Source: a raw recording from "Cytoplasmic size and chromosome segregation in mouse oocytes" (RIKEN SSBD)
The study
The authors halve or double the cytoplasm of mouse oocytes, film controls alongside, and examine the acentrosomal spindle, chromosome behaviour and anaphase entry in meiosis I.

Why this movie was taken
It is one of many recordings made to compare oocytes with different cytoplasmic volumes. Whether this oocyte is halved, doubled or control was not recorded, nor was the stage at the first frame. Left panel: confocal fluorescence, a maximum projection of 11 planes 4 µm apart. Markers are not named: green (EGFP) is probably spindle microtubules and magenta (mCherry) probably chromosomes, both inferred. Right panel: transmitted light, middle plane only. There are 200 frames, about 5.03 min apart, from 0 to 1000 min; 10 are missing and black. The field is 53 µm (0.119 µm per pixel), so a cell may not fit entirely. Whole-field jumps are probably microscope re-centring. Images are smoothed, gamma 0.8, with fixed contrast per channel; a weak channel can show mostly background, and bleaching is uncorrected. The recording was not chosen for its content and may be uneventful.

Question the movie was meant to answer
How do the spindle and chromosomes behave over time in this oocyte, and does this vary with cytoplasmic size across the set?

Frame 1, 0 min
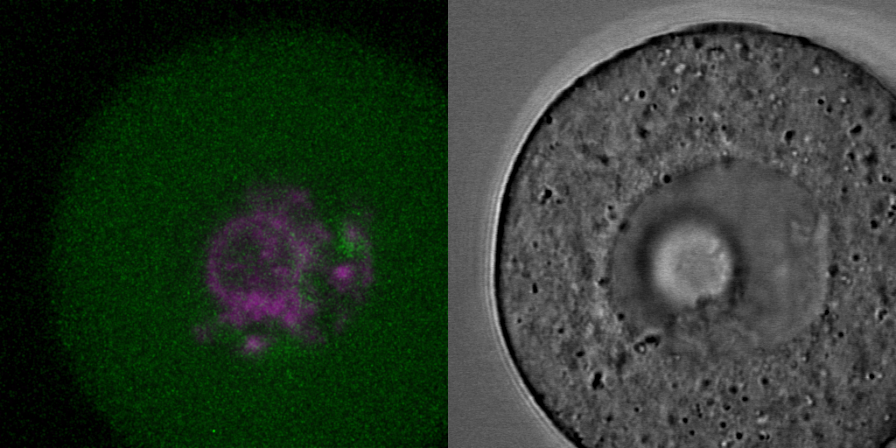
This is a mouse oocyte at or near the end of prophase I arrest. Its large nucleus, the germinal vesicle, still stands out as a smooth, organelle-poor region about 26 µm across with a prominent nucleolus. The probable chromosome marker rings the nucleolus and gathers in clumps beside it and toward the nuclear edge, suggesting condensing bivalents.

In other mouse oocytes, rising CDK1 activity breaks down the envelope. Microtubules then grow from many acentriolar MTOCs and around chromatin, and self-organise into a bipolar spindle without centrosomes. Bivalents align over hours, until APC/C activation cleaves cohesin and homologues separate, with one set entering a polar body. Cytoplasmic volume could alter the supply of spindle components and dilute the checkpoint signal that delays anaphase, which is what the set compares.

Here no spindle exists yet. The probable microtubule marker is diffuse through the cytoplasm, apart from a small focus at the nuclear margin, perhaps an MTOC, near a fold in the boundary. That boundary is indistinct on the side below the nucleolus, so breakdown may be imminent or beginning; one frame cannot decide. The visible arc implies a diameter near 57 µm, smaller than a typical 75–80 µm oocyte, which hints at halved cytoplasm but does not prove it.

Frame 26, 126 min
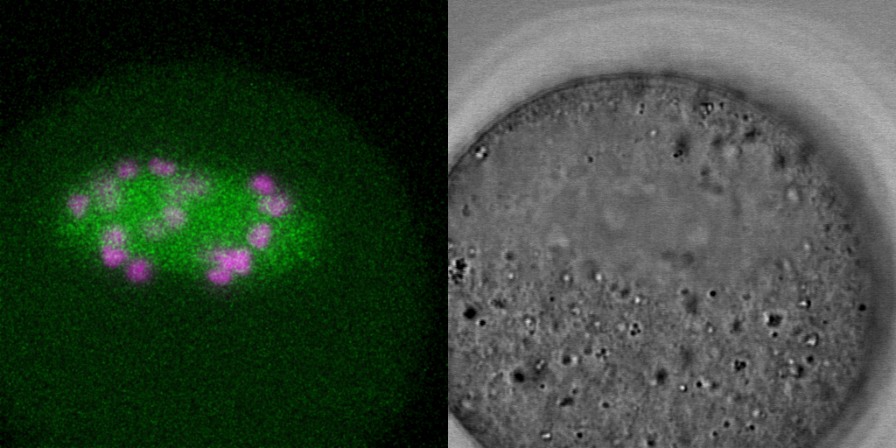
The oocyte has broken down its germinal vesicle and built an elongated spindle without centrosomes. The nucleus and nucleolus are still present at 5 min and gone by 10 min, when chromatin has already drawn together, so breakdown takes one interval or less. Microtubules thicken around this chromatin by 35–40 min, probably nucleated by MTOCs and stabilised by chromatin-dependent Ran-GTP, and at 40–50 min they form a nearly round mass about 20 µm long. Between 40 and 60 min the clump resolves into separate bivalents, many on the outside of this mass. The spindle then stretches quickly, to about 33 µm by 85 min, and is slightly shorter and wider by 126 min. In other mouse oocytes a round spindle elongates only gradually into prometaphase and metaphase, as KIF11 slides antiparallel microtubules while bivalents gather in an equatorial belt (PMC12457643); here it lengthens before any belt forms.

The bivalents have not congressed: many occupy arcs near opposite ends, with a few between, although their spread along the spindle has begun to narrow. This could mimic anaphase, but the same scatter existed earlier, so prometaphase is more likely, with kinetochore attachments probably still immature. Measured against the oocyte's own outline, the spindle centre has moved from about 3 µm to 9 µm off the oocyte's centre, so stage drift is not the cause, though rolling could add to it. The spindle lies side-on to the nearer cortex.

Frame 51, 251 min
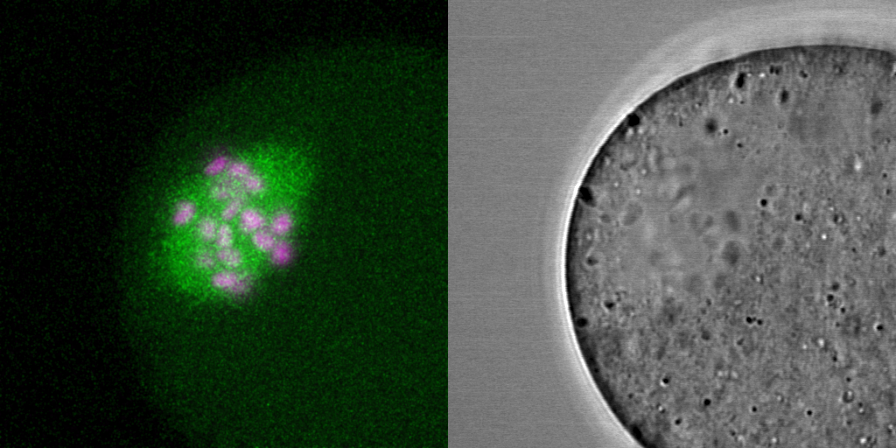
The oocyte is gathering its bivalents toward the spindle equator, confirming that the earlier scatter was prometaphase and not anaphase. Bivalents leave the two ends first: by 166 min most lie in a broad central belt, and by 211 min they form a loose band across the spindle with at least one lagging to one side. Kinetochores are probably gaining and correcting attachments, while chromosome arms are pushed by chromokinesins.

As the bivalents congress, the spindle becomes shorter and stouter, from about 31 µm at 126 min to 28 µm at 196 min, 26 µm at 211 min and 22 µm by 251 min, while it widens by 1–2 µm. Because it shortens before it turns and does not become thinner, much of this is probably real reshaping, as opposing sliding and pole-focusing forces rebalance. From 206 to 241 min the spindle axis and the direction to the nearest cortex turn together, so the whole oocyte is rolling; the bivalents spread again into a cluster at 241–251 min, so an oblique view probably adds to the shortening at the end.

No homologues have visibly separated. The spindle centre now lies about 15 µm from the oocyte's centre, just over half the radius, and its nearer end within about 6 µm of the cortex in projection. This is compatible with actin-driven migration, but rolling in depth could contribute.

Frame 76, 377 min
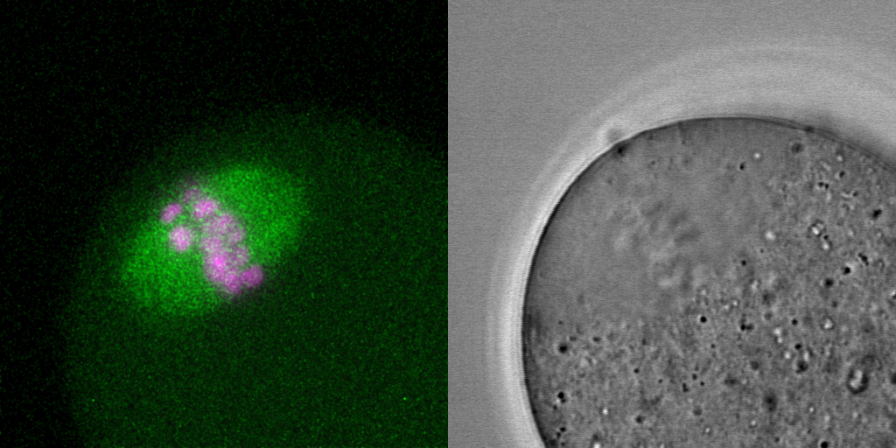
The oocyte is drawing its bivalents into a tighter metaphase-like plate without yet entering anaphase. From 271 to 357 min they stay in a loose, shifting cluster around the spindle middle. By 377 min most form a band across the long axis, with their spread along the spindle little more than half that at 251 min, although two or three still sit to one side. Kinetochores are probably approaching stable bi-orientation, but a more edge-on view of the plate could contribute.

The spindle stays short and stout throughout, about 21–24 µm long and 14–15 µm wide, and does not return to the 30 µm length of prometaphase even when its outline is clear and the plate is nearly edge-on. The earlier shortening was therefore mostly real, with tilting accounting for only a few micrometres.

The spindle centre keeps its distance from the oocyte's centre, 14–15 µm, so it is not moving closer to the cortex in this interval; the organelle-poor zone that now reaches the cortex more likely reflects cleared cytoplasm or a different section. In projection, the spindle lies roughly parallel to this cortex. In other mouse oocytes, one pole usually leads toward the cortex before polar body extrusion. Neither homologue separation nor extrusion is visible.

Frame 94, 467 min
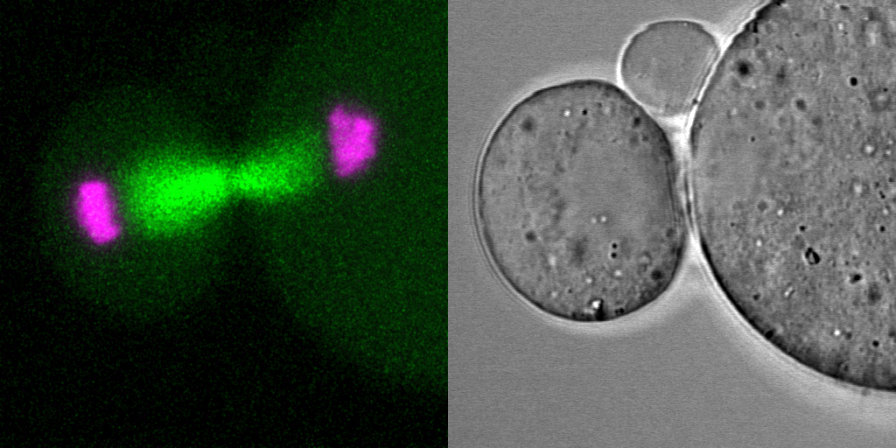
The oocyte has entered anaphase I and is completing a strongly asymmetric division. The bivalents hold a band across the spindle until 422 min, loosen by 432 min, and by 437 min have resolved into many smaller, elongated pieces spread along a spindle still about 23 µm long. At 442 min two matching sets lie about 15 µm apart on a spindle stretched to 27 µm, confirming that homologues have separated, probably as APC/C activation lets separase cleave arm cohesin, roughly 7 h after nuclear breakdown.

At that moment the anaphase spindle still lies parallel to the cortex, and two smooth, granule-poor bulges lift the cortex beside it. By 457 min the spindle has swung so that one set sits in a large polar body and the other in the oocyte, 30 µm apart, so most of the separation and the protrusion happen within 15 min. In other mouse oocytes, a parallel spindle near the cortex divides asymmetrically only if one pole anchors there and protrudes; otherwise cleavage becomes nearly equal (PMC6168559). By 467 min the sets are compact, with no visible laggards, and microtubules between them narrow to a waist about 3 µm wide with a dark gap, suggesting that a contractile ring has squeezed the central spindle into a forming midbody. Complete abscission cannot be judged.

The polar body measures about 25 by 29 µm, large for this oocyte, perhaps because the side-on spindle first had to turn. No zona pellucida is visible to confine it. A third body, 12 µm across, lacks detectable chromosomes and may be what remains of the second bulge.

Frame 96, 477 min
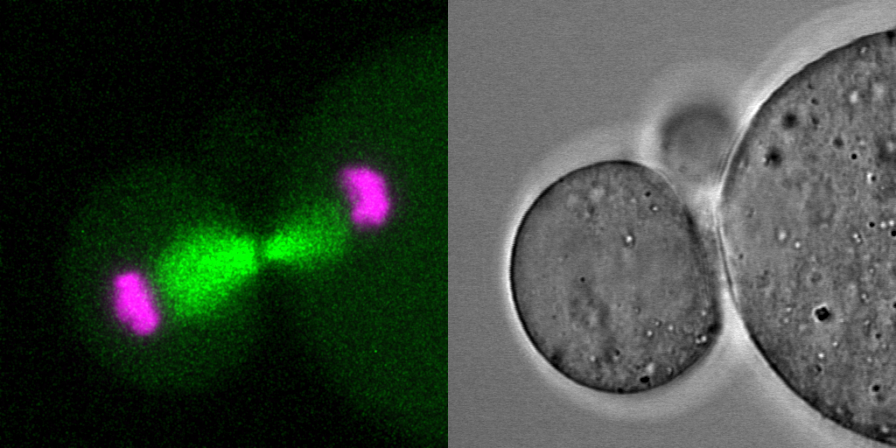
The oocyte and its polar body are in late cytokinesis, with the central spindle being compacted into a midbody while the chromosomes hold their distance. The two chromosome masses stay about 30–31 µm apart, so anaphase elongation has essentially finished. The microtubule waist sharpens over 10 min: bundles on each side taper to a narrow neck around a clearer dark gap. Contractile-ring closure and bundling of overlapping microtubules probably cause this, with dense midbody proteins perhaps excluding the marker at the gap. Microtubules still reach both sides, so a gap alone does not show abscission.

The half-spindle in the polar body remains broader and brighter than the oocyte's. Both chromosome masses stay compact, without visible nuclei, as expected if the oocyte proceeds to meiosis II without interphase.

The polar body remains about 25 by 28 µm. The division axis turns by roughly 10°, and the small third body blurs, probably because the group rolled or focus shifted rather than because it changed.

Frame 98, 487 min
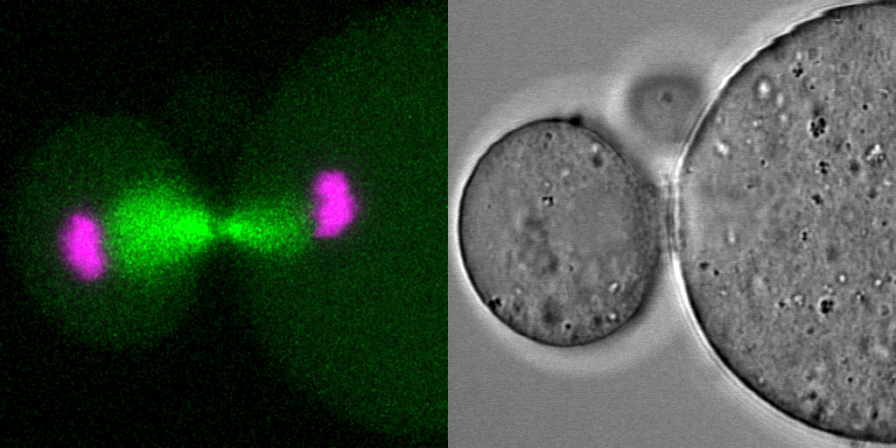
The oocyte and polar body hold their midbody with little change, and no sign yet that they have separated. The microtubule neck stays about 2.5 µm wide and the gap at its centre is no darker or brighter than 10 min earlier, so ring closure appears to have paused at this width; signal still reaches both sides, so abscission cannot be inferred. Microtubules remain brightest beside the neck, while those nearer each chromosome mass look more diffuse, especially on the oocyte side, where the total signal is now well under half that of the polar body's half-spindle. Outer half-spindle microtubules are probably disassembling as stable antiparallel bundles persist.

Both chromosome masses remain compact and about 30 µm apart, so segregation has stopped and neither has visibly decondensed. The polar body's inner face becomes rounder, and more space appears between it and the oocyte, consistent with further cortical separation. However, the division axis swings back by about 15°, opposite to its earlier turn, and rolling could contribute.

Nearly the whole oocyte outline now fits, implying a diameter near 52 µm. That is about what an oocyte of roughly 55 µm would keep after giving up this polar body, so it fits the suggestion of reduced cytoplasm without proving it; a naturally small oocyte remains possible.

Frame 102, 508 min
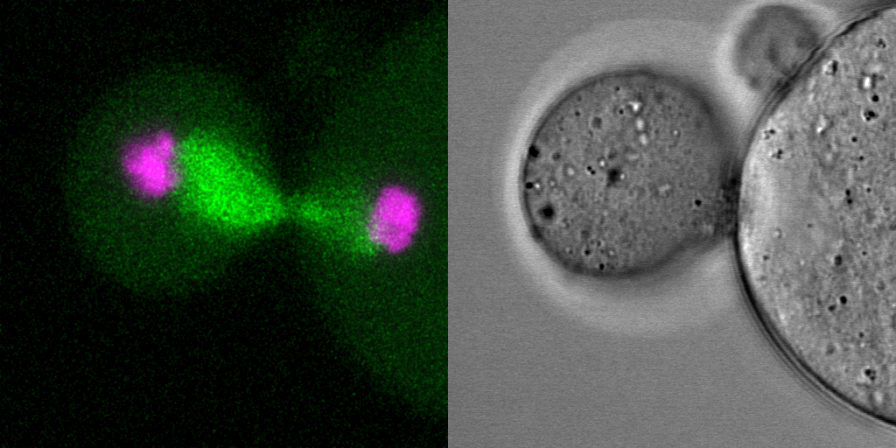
The oocyte is dismantling its side of the central spindle faster than the polar body is, while a narrow bridge still appears to join them. The oocyte's microtubules become thinner and dimmer from 497 min, losing about a third of their signal by 508 min and leaving a faint strand between neck and chromosomes. The polar body keeps a dense half-spindle that loses far less, although its brightest focus beside the neck fades by 508 min. Probably the remaining antiparallel bundles are losing stability; some microtubules now overlap the oocyte's chromosomes, but calling this the start of a meiosis II spindle would be premature.

The two chromosome masses remain condensed and about 30 µm apart. The polar body rounds up, with a short granular stalk toward the oocyte, as cortical tension might produce while a bridge persists. Its transmitted-light section looks only about 24 µm across, but its fluorescent outline is still about 29 µm, so the section is probably off its middle and it has not shrunk. Its half-spindle now bends at the neck, so it has probably pivoted on this flexible tether while the whole pair rolled; the polar body's chromosome mass also looks more lobed, perhaps from the same turn. Abscission remains unproven.

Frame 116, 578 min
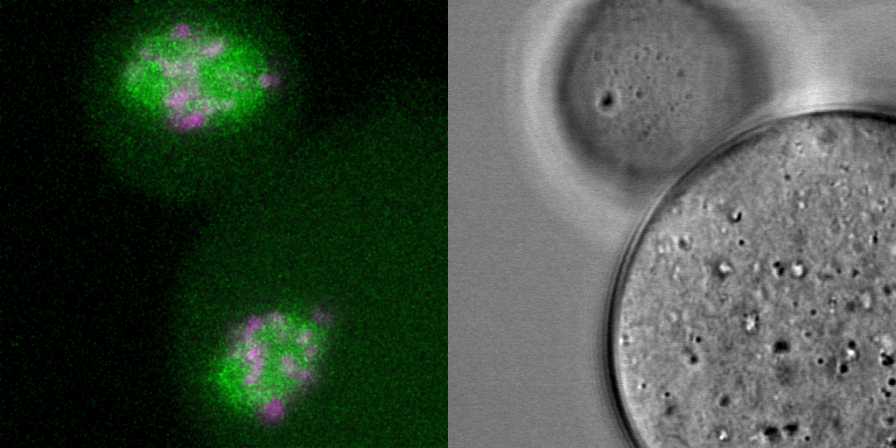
The oocyte has entered meiosis II, and its large polar body builds a second spindle about 10 min behind it. At 518 min the microtubule bridge has all but gone while both chromosome sets remain compact. The oocyte's set opens by 523 min and is resolved into separate chromosomes, probably dyads, within a new microtubule mass by 528 min. In the polar body, the leftover half-spindle draws in from the neck and the still compact chromosomes come to lie within it by 533–538 min, so its second spindle probably reuses these microtubules and does not start from nothing. No nucleus appears between the divisions, consistent with CDK1 activity rising again and chromatin-stabilised microtubules reorganising around MTOCs.

Both spindles are elongated by 543 min, to about 20 µm in the oocyte and 17 µm in the polar body. By 578 min most polar-body chromosomes form a band across its spindle, suggesting congression, with at least one outlier near an end. The oocyte's remain scattered over a shorter spindle about 14 µm long, perhaps seen obliquely, and still close to the cortex.

The polar body probably inherited enough cytoplasm to assemble this spindle. Lingering cytoplasmic continuity could also help keep the pair in step; loss of the microtubule bridge does not prove abscission.

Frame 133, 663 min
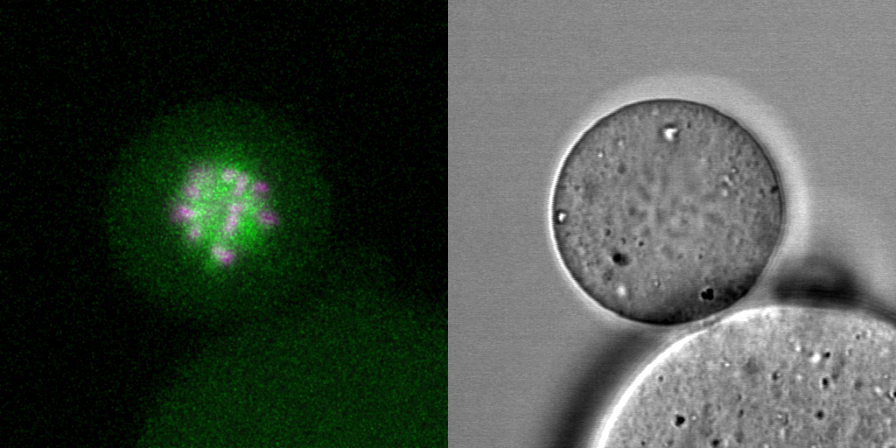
The polar body is bringing its chromosomes into a metaphase II-like plate, a state small polar bodies often do not reach. It is probably helped by the cytoplasm, tubulin and CDK1 activity it inherited. By 583–588 min its chromosomes already form a band between two dense half-spindles, and by 648 min the spindle is about 23 µm long. At least one chromosome still lies toward a pole, so congression is incomplete.

The round spindles with a ring of chromosomes at 593 and 663 min are probably this plate seen end-on, not collapse or anaphase, since the band is back within 15–20 min of the first. The polar-body spindle turns repeatedly while the oocyte's stays at the same cortex, so either the polar body pivots independently or its spindle swivels inside. A loose or severed tether is plausible.

The oocyte's chromosomes remain scattered until about 628 min, and look more band-like at 633–643 min as its spindle lengthens to about 18–19 µm; the spindle is then cut by the edge of the field and is gone by 663 min. No sister separation is visible. Mouse oocytes normally hold at metaphase II through Emi2 inhibition of APC/C (PMC1794241), but this wait is still too short to show arrest.

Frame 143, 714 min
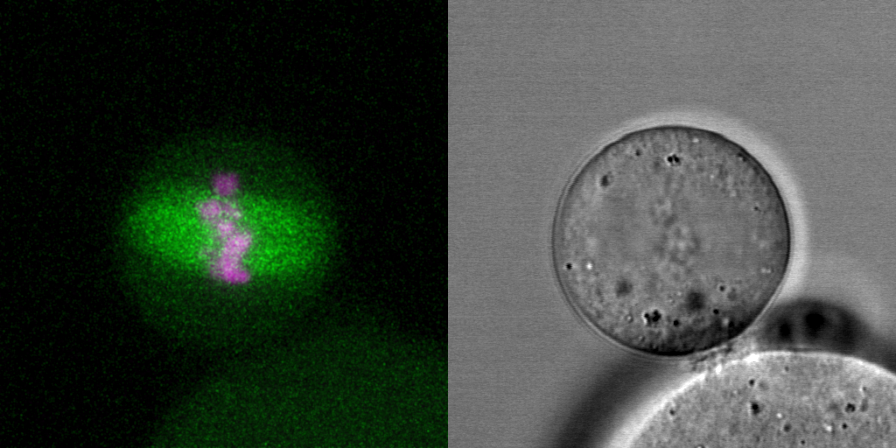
The polar body is holding its second spindle in metaphase with a tighter plate, and shows no sister separation about 3 h after that spindle formed. The round spindle at 663 min opens within 15 min into a barrel with the chromosomes across its middle, which supports the end-on reading. Since granules throughout the polar body are also rearranged as the axis swings, the whole body probably rolls, though the spindle may swivel too.

At 678 min one chromosome still lies near a pole. By 698–714 min none is seen there, and the remaining outlier sits at the plate's outer edge, level with the equator. If it is the same chromosome, it has congressed, probably by kinetochore motors and attachment correction, but projection could hide another.

The spindle, about 25 µm long, nearly spans the 28 µm polar body, so the cortex may limit its elongation. Its stable length and plate fit inherited Emi2 restraining APC/C, though slow checkpoint satisfaction is also possible. The oocyte's own spindle remains out of view.

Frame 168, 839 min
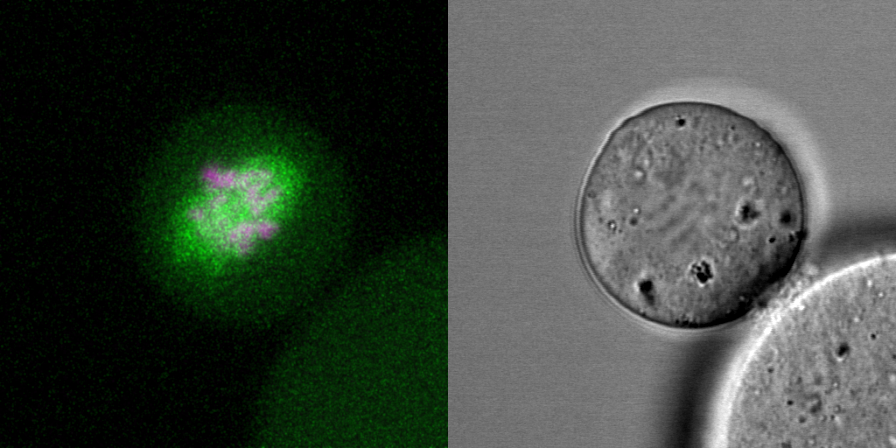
The polar body is still holding its second spindle at metaphase, about 5 h after that spindle began to form. Its chromosomes do not stay equally tight: near 739 min they spread into a broad cluster as the spindle looks a few micrometres shorter, then by 759–774 min they are back in a compact band between two dense half-spindles. The plate therefore either loosened briefly or was seen obliquely, and recovered within about 20 min. The outlier at the plate's edge at 714 min now lies closer to the rest.

From about 784 min the spindle axis swings, by some 35° within 15 min and nearly 50° by 829 min, and from 799 min the chromosomes again spread into a broad cluster. By 839 min the spindle looks about 5 µm shorter than at 774 min. Granules shift throughout the polar body at the same time, so it is probably rolling and exposing the plate obliquely. Loosened alignment or early sister separation could look similar, but by 839 min, 40 min after the spread began, two separated sets have not appeared and the spindle has not elongated, which makes anaphase unlikely.

This longer wait strengthens the case for an Emi2-type arrest, though persistent checkpoint signalling remains possible. Granular material still fills the contact with the oocyte, probably remnants of the division stalk, but does not show continuity. The oocyte's spindle remains unseen.

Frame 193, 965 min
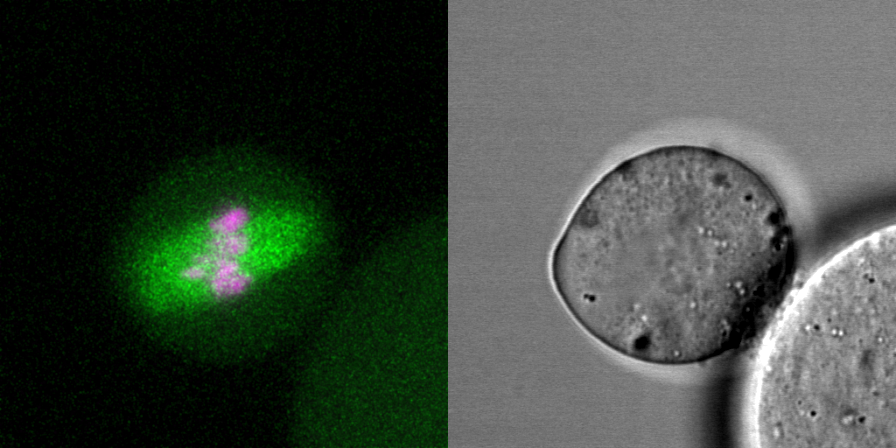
The polar body still holds its second spindle at metaphase, about 7 h after that spindle formed, while its cortex deforms repeatedly beside one spindle pole. The chromosomes return from a broad cluster to a band by 925 min as the spindle regains the length it had at 774 min. This supports an oblique view at 839 min rather than anaphase. At 965 min at least one chromosome sits off the plate toward the pole farther from the oocyte, but two sets have not separated. The long hold fits Emi2 restraint, although a checkpoint delay remains possible.

By 859 min, a smooth, organelle-poor bulge stands out at the cortex facing away from the oocyte. It rises and sinks between about 1 and 3 µm within 5–15 min and is a blunt point by 965 min, yet for over 100 min it stays beside the same spindle pole. That fixed position makes rolling alone a poor explanation. The spindle may be pushing on a soft cortex, or actomyosin there may be contracting and releasing the membrane as blebs; in mouse eggs, chromosomes can organise cortical actomyosin without a spindle (PMC3179692). Without cleavage, this is not second polar body extrusion. Granules crowd the oocyte-facing side, probably excluded by the spindle, though rolling also rearranges them.

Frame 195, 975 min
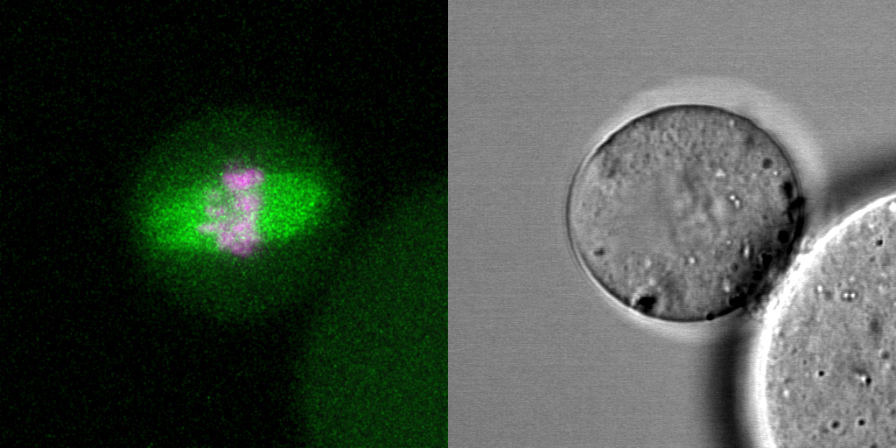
The polar body is relaxing its cortex back to a rounder shape while its second spindle stays in metaphase. The blunt point at 965 min becomes a broad, smooth curve within 5 min and is nearly gone by 975 min, although the same spindle pole still lies close beneath it. Since the spindle remains about 23–25 µm long, steady pushing by the pole alone explains the bulge poorly. Fluctuating actomyosin tension, perhaps tuned by chromatin-derived Ran-GTP, now seems likelier, but the spindle axis turns by roughly 10° and granules shift, so rolling could also have carried the point out of the transmitted-light plane.

The chromosomes form a tight band at 970 min, then a slightly looser one at 975 min, with several on the side farther from the oocyte. Two matching sets have not formed, so a tilted plate or chromosomes oscillating around the equator fits better than sister separation.

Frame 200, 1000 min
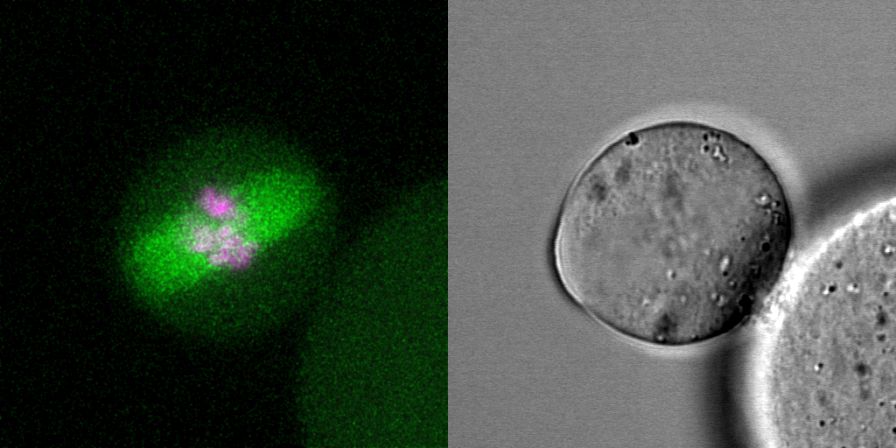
The polar body ends the recording still holding its second spindle at metaphase, nearly 8 h after that spindle began to form. Its chromosomes loosen from a band into a cluster, with one bright chromosome or small group set apart by 1000 min. That gap runs across the spindle, near the equator, rather than opening between the poles, so an uneven or tilted plate fits better than sister separation. The spindle still reads about 23–26 µm long. Emi2 restraint remains likely but untested.

The cortex beside the pole farther from the oocyte bulges again at 985 min, rounds up by 995 min and lifts slightly by 1000 min. This recurrence favours fluctuating actomyosin tension near the spindle, although the bulge may also pass through the imaged plane: granules along the cortex shift in the same direction as the spindle axis turns, about 20°, suggesting that the whole body rolls.

The oocyte's own meiosis II outcome remains unseen, and this recording alone cannot show an effect of cytoplasmic size.

